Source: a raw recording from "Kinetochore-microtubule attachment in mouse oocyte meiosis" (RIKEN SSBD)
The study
The authors examine how the stability of kinetochore-microtubule attachments is controlled during meiosis I in mouse oocytes, including the roles of Aurora B/C kinases and PP2A phosphatase.

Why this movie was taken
It is one of several raw recordings of oocytes expressing different PP2A regulatory subunits (B56, B55 or PR72), apparently made to compare where they localise. Here the subunit is B56, according to the folder name; the isoform is not given. No drug or other treatment is mentioned. Left panel: fluorescence, maximum projection of 17 planes 1.5 µm apart; green is B56 fused to three mEGFPs, magenta is H2B-mCherry (chromosomes). Right panel: transmitted light, middle plane only. The field is 30 µm wide, so only part of the oocyte is seen. 66 frames, about 15 min apart, from 0 to 976 min; the meiotic stage at time 0 is not recorded. One frame is missing and black. Whole-field jumps are probably the microscope re-centring on the chromosomes. Images are smoothed, gamma 0.8, with fixed contrast per channel set for this movie alone; weak signal may be mostly background, and bleaching is uncorrected. Projection hides depth. The recording was not selected for what it shows.

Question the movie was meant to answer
Where is the B56 fusion in the oocyte relative to the chromosomes, and does its distribution change over time?

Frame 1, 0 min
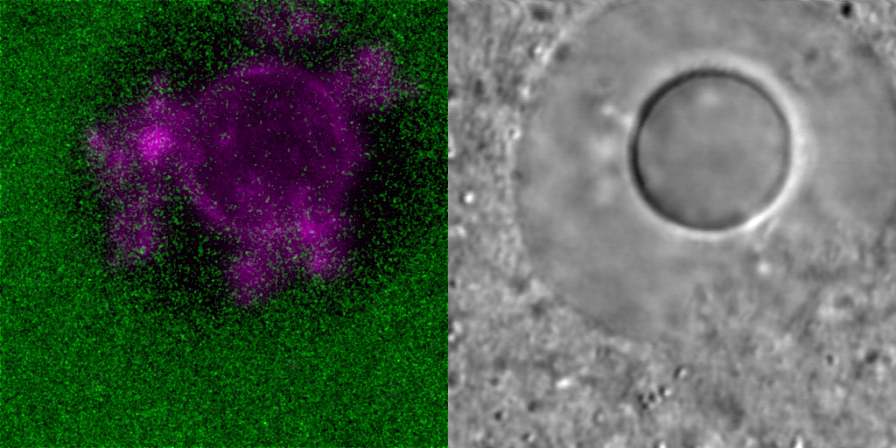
This fully grown mouse oocyte is still in prophase I arrest, before nuclear envelope breakdown. Transmitted light shows an intact germinal vesicle, a large smooth nucleus bordered by granular cytoplasm, with a nucleolus about 10 µm across. H2B-mCherry shows the chromatin as a shell around the nucleolus and as clumps reaching into the nucleoplasm, not as separate condensed bivalents. In other work, such a perinucleolar rim marks oocytes that have largely silenced transcription and are competent to resume meiosis.

The B56 fusion is mainly cytoplasmic. Its signal drops sharply in the nuclear area even though the projection spans about 24 µm of depth, so the envelope is probably keeping most of it out. The sparse specks over chromatin look like noise and are not evidence of binding.

When Cdk1 activates, the envelope should break down, the chromosomes condense and a spindle assemble. B56 subunits direct PP2A to its substrates. From other work, B56 recruited to kinetochores, largely through BubR1, counteracts Aurora B/C phosphorylation and so stabilises microtubule attachments, whereas centromeric PP2A-B56 bound to shugoshin protects cohesin. The movie can test whether B56 gathers on chromosomes once the nuclear barrier goes, and when.

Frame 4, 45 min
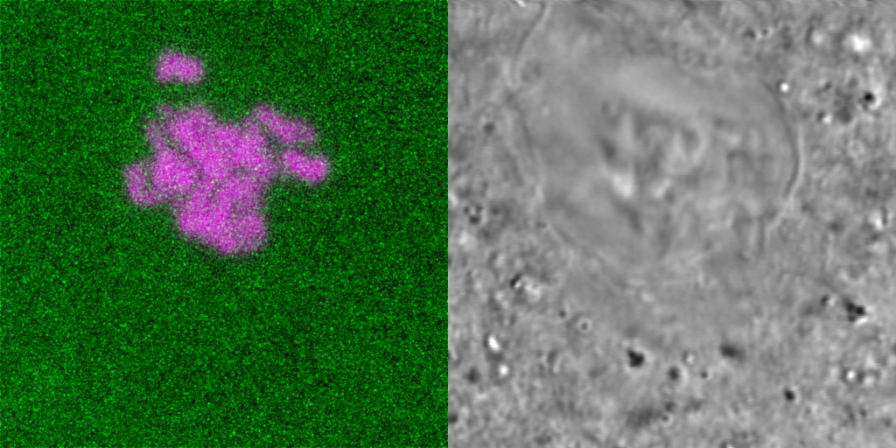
The oocyte has resumed meiosis: the germinal vesicle broke down between 15 and 30 min, with the nucleus still intact and B56-excluding at 15 min. By 30 min the nucleolus has gone and B56 fills the former nuclear space at about cytoplasmic level, so the permeability barrier has opened. Rising Cdk1 activity probably drives this by phosphorylating lamins, nuclear pore proteins and condensins.

The chromatin has drawn together from around the nucleolus, and H2B-mCherry brightens as it compacts. By 45 min stubby, bivalent-like bodies can be told apart at the edge of the cluster, one lying separately, so condensation is continuing. A smooth, organelle-poor zone with a curved border still surrounds them; the border may be leftover envelope or ER membrane, but it no longer holds B56 back.

B56 now has access to the chromosomes, yet the speckle over them forms no clear paired foci. Any kinetochore recruitment is weak, or hidden by the soluble pool and noise.

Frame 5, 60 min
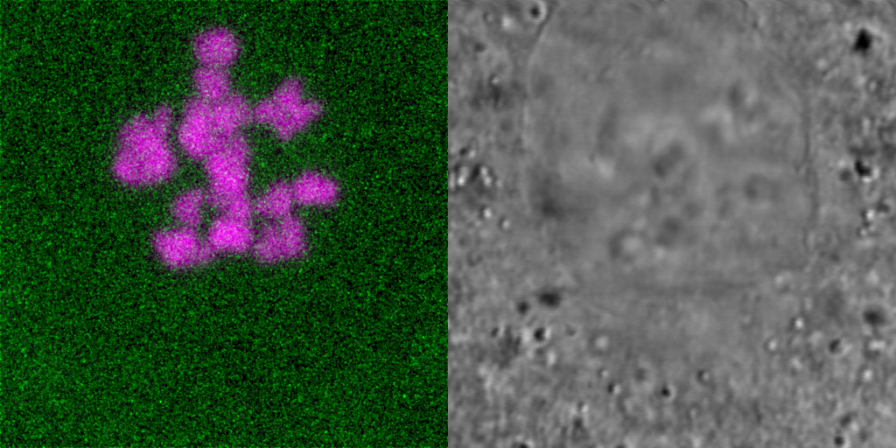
The oocyte is resolving its chromatin into individual bivalents and spreading them apart. The crowded mass of 45 min has opened into smaller bodies with clear gaps between them. One is a four-armed cross about 4 µm wide, the shape expected of homologues held by a single interstitial chiasma, though other bodies still overlap in projection. Condensin and topoisomerase II probably drive the shortening and untangling. The spreading suggests that early microtubules are also pushing the chromosomes outward, as in other mouse oocytes soon after envelope breakdown, but tubulin is unlabelled and no spindle is discernible here.

The organelle-poor zone persists around the bivalents, its border fainter and less rounded, which fits continued loss of whatever membrane lined it.

B56 remains diffuse, with no paired foci on the bivalents, even on the isolated cross. Its displayed signal falls by about a third since 45 min, over the chromosomes and in the surrounding cytoplasm alike. A loss so uniform says nothing about binding; a shift in focal depth or bleaching could explain it.

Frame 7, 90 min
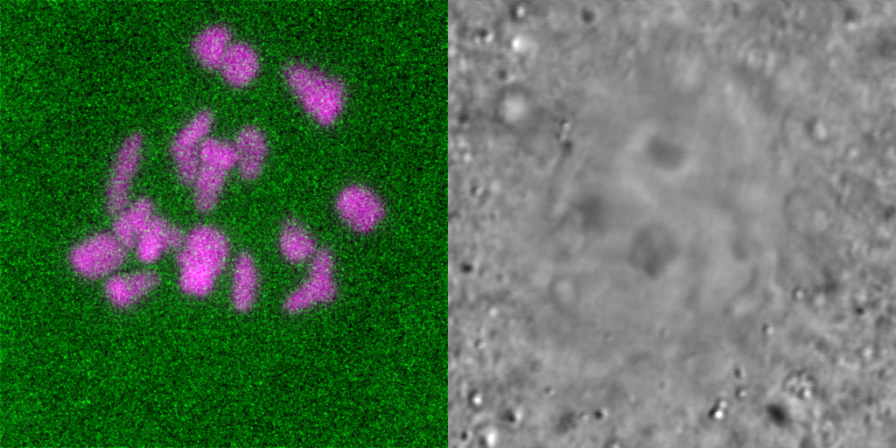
The oocyte is scattering its bivalents outward. Between 60 and 90 min, the group widens from about 15 to 21 µm, and the connected column at its core breaks into mostly separate bodies with open gaps, the outermost lying well away from the rest. Several bivalents are now slender rods, one about 5 µm long, which suggests continuing condensation and perhaps stretching, though an edge-on view could look similar. In other mouse oocytes at this stage, a growing microtubule ball carries chromosomes to its surface, a likely cause here. No metaphase-like alignment is visible yet.

The thin border around the organelle-poor zone is gone by 75 min, so leftover membrane has probably dispersed, yet granules still stay mostly outside it.

B56 remains diffuse at similar levels among the bivalents and in surrounding cytoplasm, without paired foci even on isolated ones. Its signal has recovered since 60 min, so the earlier dip was not bleaching and more likely reflected sampling depth or fluctuation.

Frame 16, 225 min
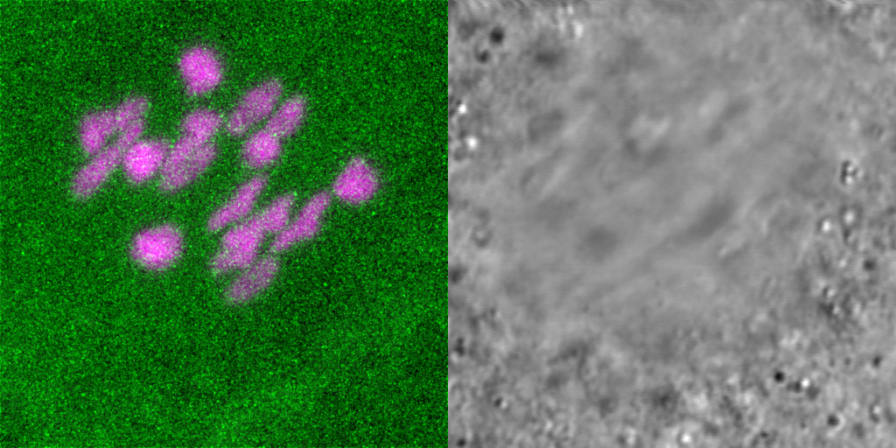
The bivalents are becoming co-oriented, which suggests that the spindle has gone from a microtubule ball to a bipolar array. At 90 min their axes pointed in mixed directions. From 135 to 150 min many gathered into a loose band with their rods lying roughly across it, and by 225 min most elongated bivalents share one diagonal axis. Transmitted light shows faint streaks along the same axis, probably spindle fibres, inside a granule-poor zone.

The parallel elongation implies that homologous kinetochores are being pulled toward opposite poles while chiasmata hold the pairs together. Rounder bodies may be short bivalents, end-on views or ones not yet under tension. One bivalent strayed about 9 µm from the band at 135 min and remains apart, though closer. This is prometaphase, without a tight plate.

B56 remains largely diffuse. A few specks near rod tips at 180 and 225 min lie where kinetochores should be, but they are unpaired and barely above noise. B56 signal is slightly higher away from the chromosomes at 225 min, possibly because the spindle region holds less cytosol.

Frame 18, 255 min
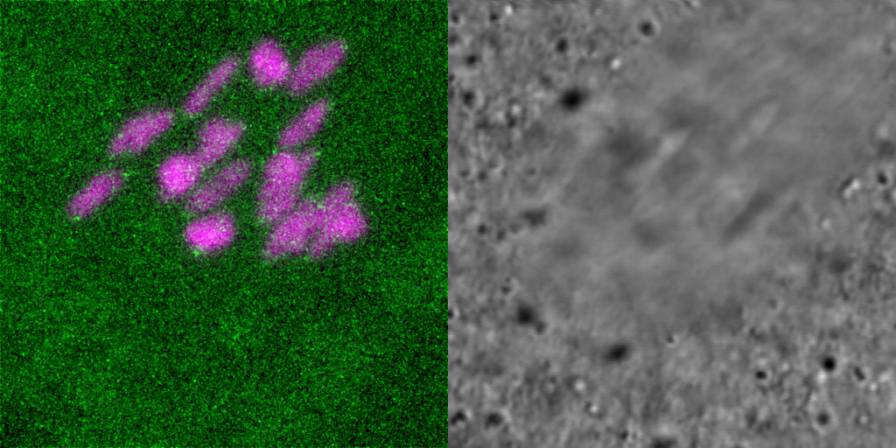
The oocyte has oriented most of its bivalents but has not brought them to an equator. By 255 min nearly all the rods lie parallel, some about 5 µm long, which fits homologous kinetochores pulled toward opposite poles and held by chiasmata. The group has not tightened into a plate: its spread along this axis grows from about 12 to 17 µm, while it narrows slightly across. A lengthening bipolar spindle with unbalanced pulling on each bivalent could explain this, though tilt in projection may contribute. The stray bivalent had moved close to its neighbours by 240 min, so it is not lost from the spindle. About four compact bodies remain round, perhaps end-on or not yet stretched.

Several transmitted-light streaks coincide with bivalents, so my earlier reading of them as spindle fibres was too confident.

B56 is starting to gather on the bivalents, although most of it stays diffuse. About eight small foci stand clear of noise on the chromosomes at 240 min and about six at 255, whereas comparable spots are absent from the nearby cytoplasm. They remain visible as soluble signal falls by about a quarter. Several sit at rod tips or the edges of compact bodies, where kinetochores should lie, but they are faint, rarely paired and present on only a minority of rods.

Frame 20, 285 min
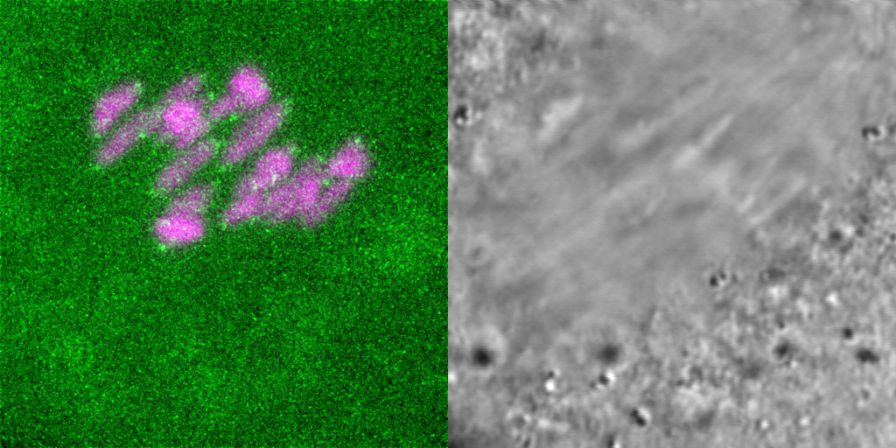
The oocyte is now drawing its bivalents toward a spindle equator. Their spread along the shared rod axis falls from about 17 to 11 µm, leaving a stepped band roughly perpendicular to it. One bivalent stands about 6 µm from its nearest neighbour at 270 min but joins the band's end by 285 min, so congression is under way though not finished. Opposing pulls on homologous kinetochores, plus motors pushing chromosome arms, probably centre the bivalents. Fine transmitted-light streaks now run parallel to the rods and past the bivalents, making spindle fibres a better explanation than before.

B56 continues to gather at bivalent ends. A spot at one compact body's outer edge, already visible at 255 min, brightens by 270 and remains at 285 min, so at least one focus persists. The number standing clear of noise rises from about six at 255 and 270 to about thirteen at 285 min, with none nearby in the cytoplasm. Several rods now carry tip foci, some apparently at both ends, where kinetochores should lie. B56-PP2A there could stabilise attachments as the bivalents align. The foci remain weak, and the diffuse signal also rises, so part of the gain may be optical.

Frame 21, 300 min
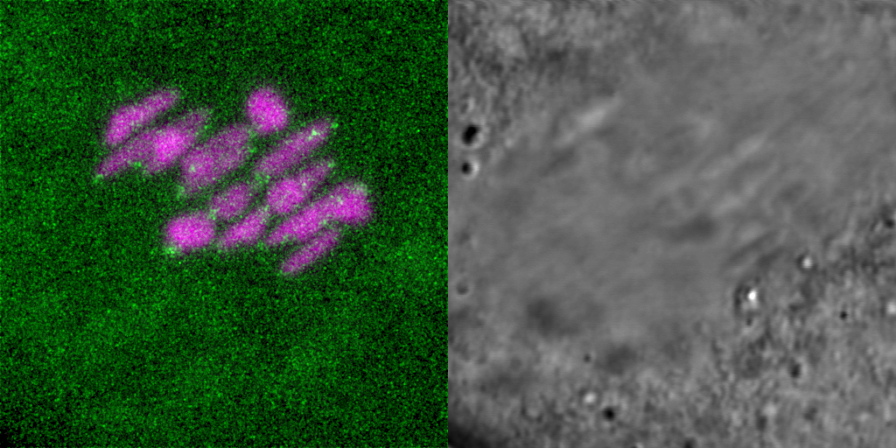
The oocyte keeps its bivalents under bipolar tension, but they have not tightened into a plate. Nearly all the rods still share one axis, and the crowded group at one end of the band at 285 min has opened into separate parallel rods. The band stays stepped, with little change in its spread along that axis, so congression has slowed or paused over this interval. Repeated loss and remaking of attachments could explain this.

B56 now stands out better at bivalent ends. The soluble signal falls across the field, yet small foci remain at or just inside several rod tips and beside the compact body where a spot was already present at 285 min. This weakens my caveat that the tip foci came from an optical gain. Their placement fits kinetochores, where PP2A-B56 would oppose Aurora B/C, though without a kinetochore marker, centromeric binding cannot be excluded. Most B56 remains diffuse, and not every rod has foci at both ends.

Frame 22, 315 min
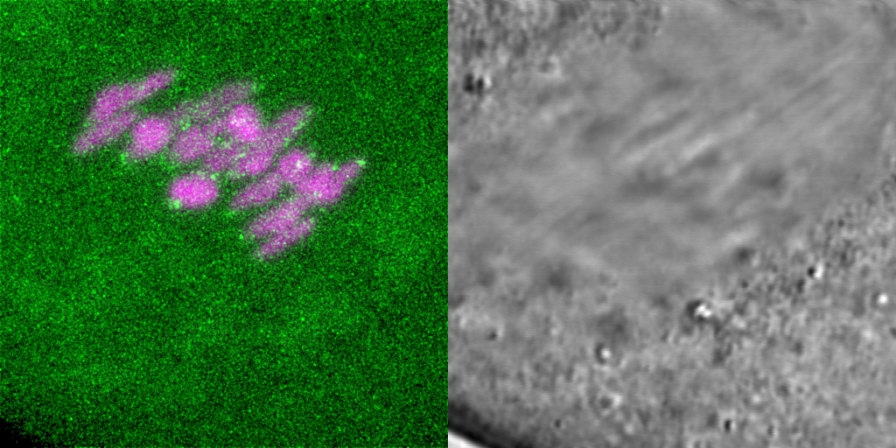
The oocyte keeps its bivalents under bipolar tension and shifts a few of them, without drawing the group as a whole closer to the equator. The two most displaced compact bodies moved inward: relative to their neighbours, the one on the upper flank advanced about 2 µm into the band, and the one on the opposite flank moved a similar distance along the shared axis. Congression by opposing kinetochore pulls and arm-pushing motors could do this, though depth could mimic it. The group's spread along the rods has not shortened since 300 min, so the slowing I noted then continues overall. Transmitted-light streaks roughly parallel to the rods now extend well past the chromosomes, which strengthens the case for a bipolar spindle.

B56 keeps its focus at the outer end of the lower compact body as that body moves, and another lies at its opposite end. This pairing along the spindle axis is what sister kinetochores of joined homologues would show. Foci also mark several rod tips. Soluble signal has rebounded across the field, so its level still cannot be read as B56 turnover.

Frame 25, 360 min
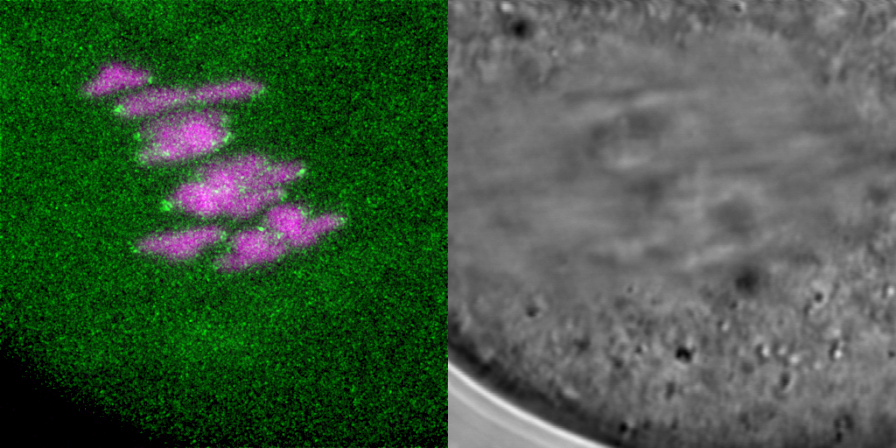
The oocyte is turning its spindle, or rolling as a whole, while bivalents stay under bipolar tension. Between 315 and 360 min the rods and the transmitted-light streaks swing the same way by about 15 degrees, as expected if both belong to one array. The two compact bodies that projected to one side were still apart at 345 min, but by 360 min they appear merged into neighbouring groups. Congression could explain this, though turning can also stack bivalents in depth. The band's spread along the rod axis has not clearly shortened, so this is still late prometaphase. The nearest visible cortex also comes about 6 µm closer to the centre of the chromosome group, from about 24 to 18 µm and nearer in each successive frame. Early spindle migration would do this; so could an oocyte shift.

B56 now marks many bivalent ends, most strongly a cluster on one compact body at 345 min, and several groups have foci at opposite ends. Foci were already clear at 330 min against bright soluble signal, so the later dimming alone did not reveal them. This strengthens the case for B56-PP2A at kinetochores or adjacent centromeres, where it could stabilise attachments.

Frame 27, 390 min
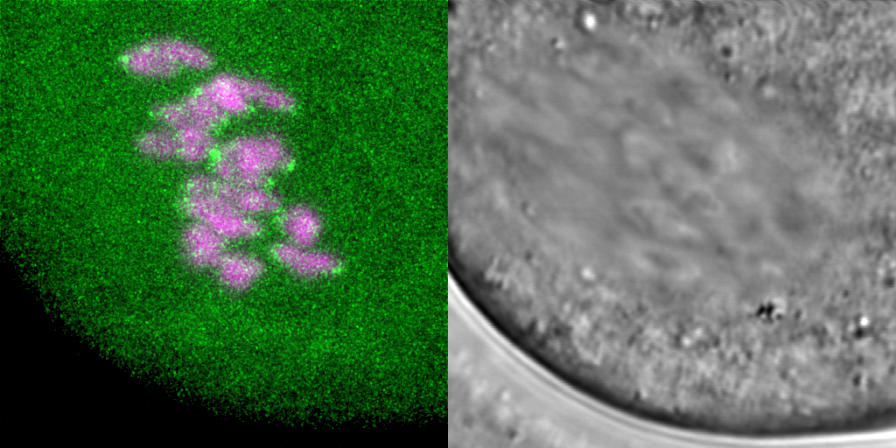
The oocyte keeps turning its spindle without tightening the bivalents into a plate. By 375 min the rods and the transmitted-light streaks have swung together by about 14 degrees. By 390 min the streaks turn some 25 degrees further, but the rods as a group do not follow and lie less parallel, so the bivalents no longer line up so neatly with the array. Rotation out of the image plane could explain the mismatch, because streaks come from one plane and bivalents from the whole projection. The visible cortex comes about 3 µm nearer the chromosomes, again fitting early spindle migration, which in other mouse oocytes depends on actin, though a roll could mimic it.

One compact body that seemed merged with its neighbours at 360 min is separate again by 375 min, so that apparent congression was at least partly overlap in depth. The bivalents remain staggered along the spindle axis, and several look shorter, probably foreshortened or under less tension.

B56 foci persist at many bivalent ends; the strongest stays at one end of a central bivalent from 375 to 390 min. They remain visible as soluble signal rises, consistent with sustained PP2A-B56 enrichment at kinetochores or adjacent centromeres.

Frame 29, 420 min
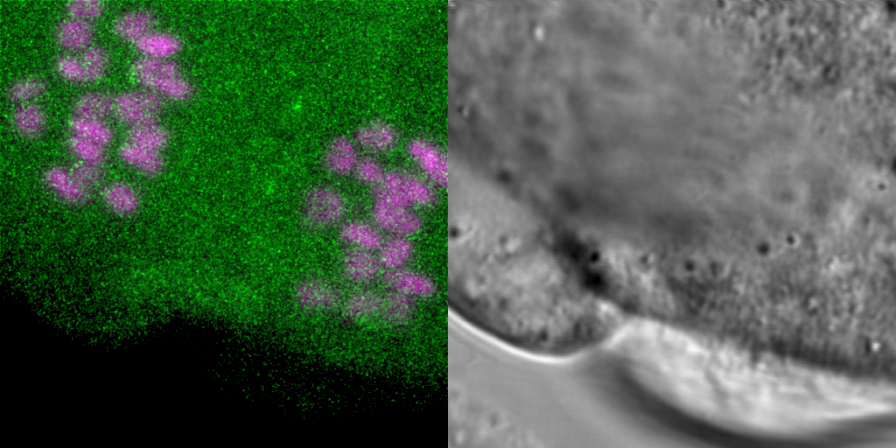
The oocyte has entered anaphase I and begun extruding its first polar body. At 405 min the bivalents still form one staggered band, and by 420 min the homologues stand in two groups about 20 µm apart, along the former rod axis. Anaphase-promoting complex activity probably let separase cut cohesin along the arms, resolving chiasmata. Many bodies look two-lobed, as sister chromatids still joined at centromeres should. No chromosome lags midway, though cropping prevents a full count.

The cortex bulges around one group and indents between the two, so a cleavage furrow, presumably actomyosin-driven, is already forming near one spindle pole. This supports earlier spindle migration and corrects my reliance on a tight plate: the staggered band was evidently aligned enough to divide.

B56 foci, still present at several bivalent ends at 405 min, have mostly disappeared from the separated chromosomes. Falling Cdk1 and BubR1 phosphorylation may release PP2A-B56, although dim, moving foci could be missed. The lone spot between the groups is unexplained.

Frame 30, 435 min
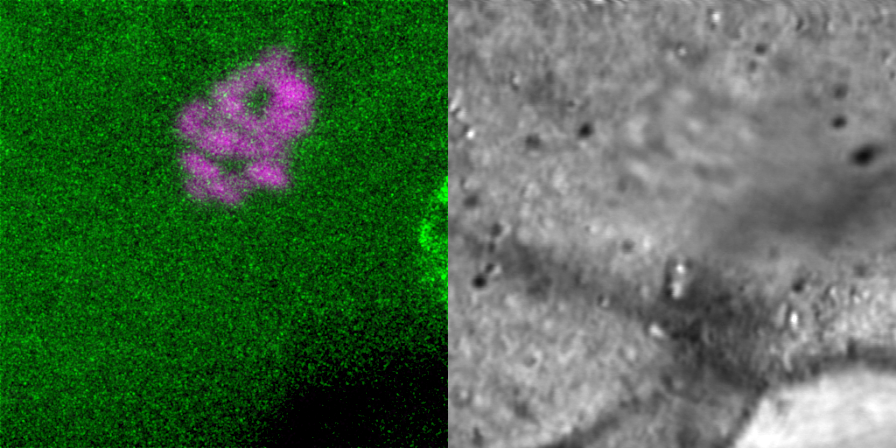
The oocyte has gone from anaphase into a telophase I-like state, its chromosomes now gathered tightly. Of the two groups at 420 min, only one remains in the field after an apparent re-centring. Its chromosomes, then mostly separate and spread over at least 12 by 14 µm, have packed into a mass about 9 by 11 µm with small gaps. Converging spindle-pole microtubules and chromosome clustering probably cause this. In other mouse oocytes no nucleus forms between the meiotic divisions, and here B56 fills the gaps with no sign of a nuclear barrier. Which group this is, and whether cytokinesis has finished, cannot be told from this view.

B56 stays diffuse over the chromosomes without foci, supporting release after anaphase onset, although packing could hide weak spots. A bright B56 arc about 9 µm long has appeared at the field's edge, roughly 14 µm away, beyond a smooth, granule-poor region resembling spindle. It could be B56 on the central spindle or around the cleavage furrow; in HeLa cells a B56-family subunit sits at the midbody and can bind the centralspindlin protein Cyk4 (PMC5586252). But the arc is cut off, and neither structure is labelled here.

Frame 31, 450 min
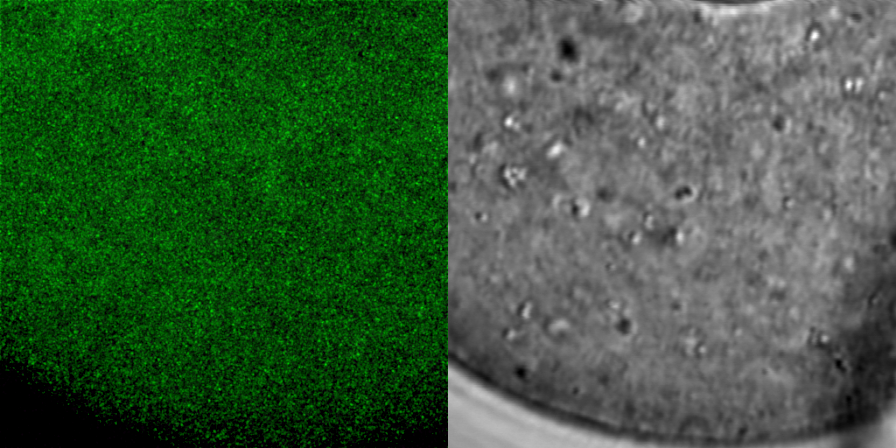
This interval shows nothing of how the oocyte's chromosomes progressed, because no H2B-mCherry mass lies in the sampled volume. Chromatin compacted in telophase would not disappear within 15 minutes, so the field has almost certainly moved to another part of the cell, or the cell has rolled. The telophase I-like state at 435 min can be neither confirmed nor updated, and the completion of cytokinesis remains open.

Transmitted light shows granular cytoplasm bounded on one side by a smooth, rounded cortex, with a second clear gap just entering on the opposite side. That gap could be a surface indentation or part of the division cleft. This is probably chromosome-free oocyte cytoplasm, although a polar body with its chromosomes out of view is not excluded.

B56 is diffuse throughout this region, without discrete foci or a cortical band, and fades toward the curved edge, as thinning cytoplasm would produce. A large soluble pool therefore remains. The bright arc is not in view, so its loss cannot be inferred.

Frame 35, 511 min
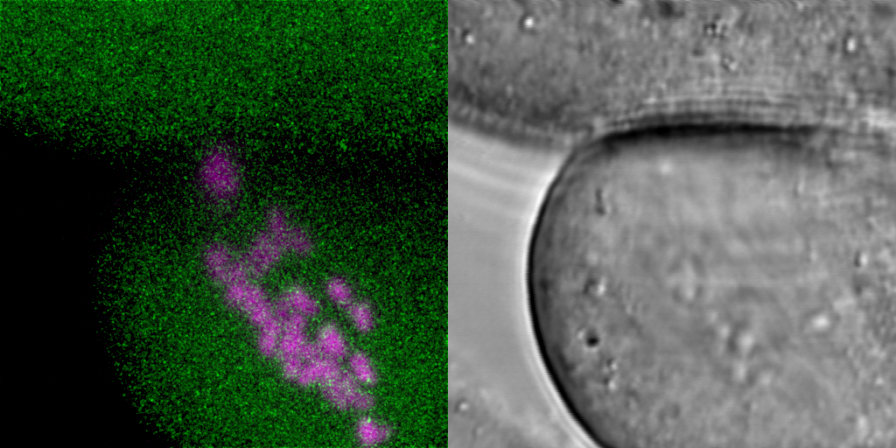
Division has left two adjoining cell bodies, and one of them holds its own set of chromosomes. A dark boundary and a B56-poor gap separate a granular cell from a smoother, rounded body at 511 min, so cytokinesis looks complete in the sampled volume, though a hidden bridge is possible. The smoother body is probably the first polar body, but both are cropped, so relative size cannot settle it. The dark corner at 450 min was this boundary entering view.

Chromatin appears in the smoother body from 480 min, and by 511 min its chromosomes form a loose band about 16 µm long, with one about 3 µm from the shared boundary. If this is the set packed at 435 min, it has since loosened. Such scatter fits a polar body better than a metaphase II plate. A speck at the granular cell's edge at 496 min may be its retained chromosomes.

B56 is diffuse in both bodies, dimmer in the smoother one; a few bright points over its chromosomes are too weak to establish rebinding.

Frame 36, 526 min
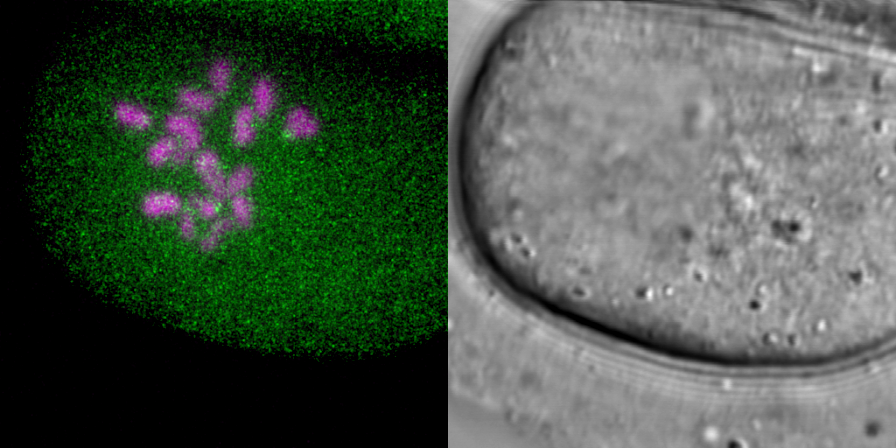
The smoother cell body is probably the first polar body, with its chromosomes now dispersing. Both of its long sides now show, only about 22 µm apart. That is far narrower than a mouse oocyte, so size supports an identity I previously thought it could not settle.

The 16 µm chromosome band has become an open patch about 14 by 13 µm, with short bodies pointing in many directions and clear gaps between most of them. The loss of an ordered spindle, or weak, unbalanced microtubule pulling, could explain this. A plate turned face-on would also look broader, but the cell outline and cortical granules mostly shift without obvious rolling. The chromosomes stay condensed in a granule-poor zone, with no sign of a nucleus re-forming.

B56 remains mostly diffuse, with more signal in the adjoining cell. Two bright spots, at the edges of separate chromosomes, stand above the noise and could mark centromeric rebinding, but most chromosomes lack one and neither spot can be traced from 511 min.

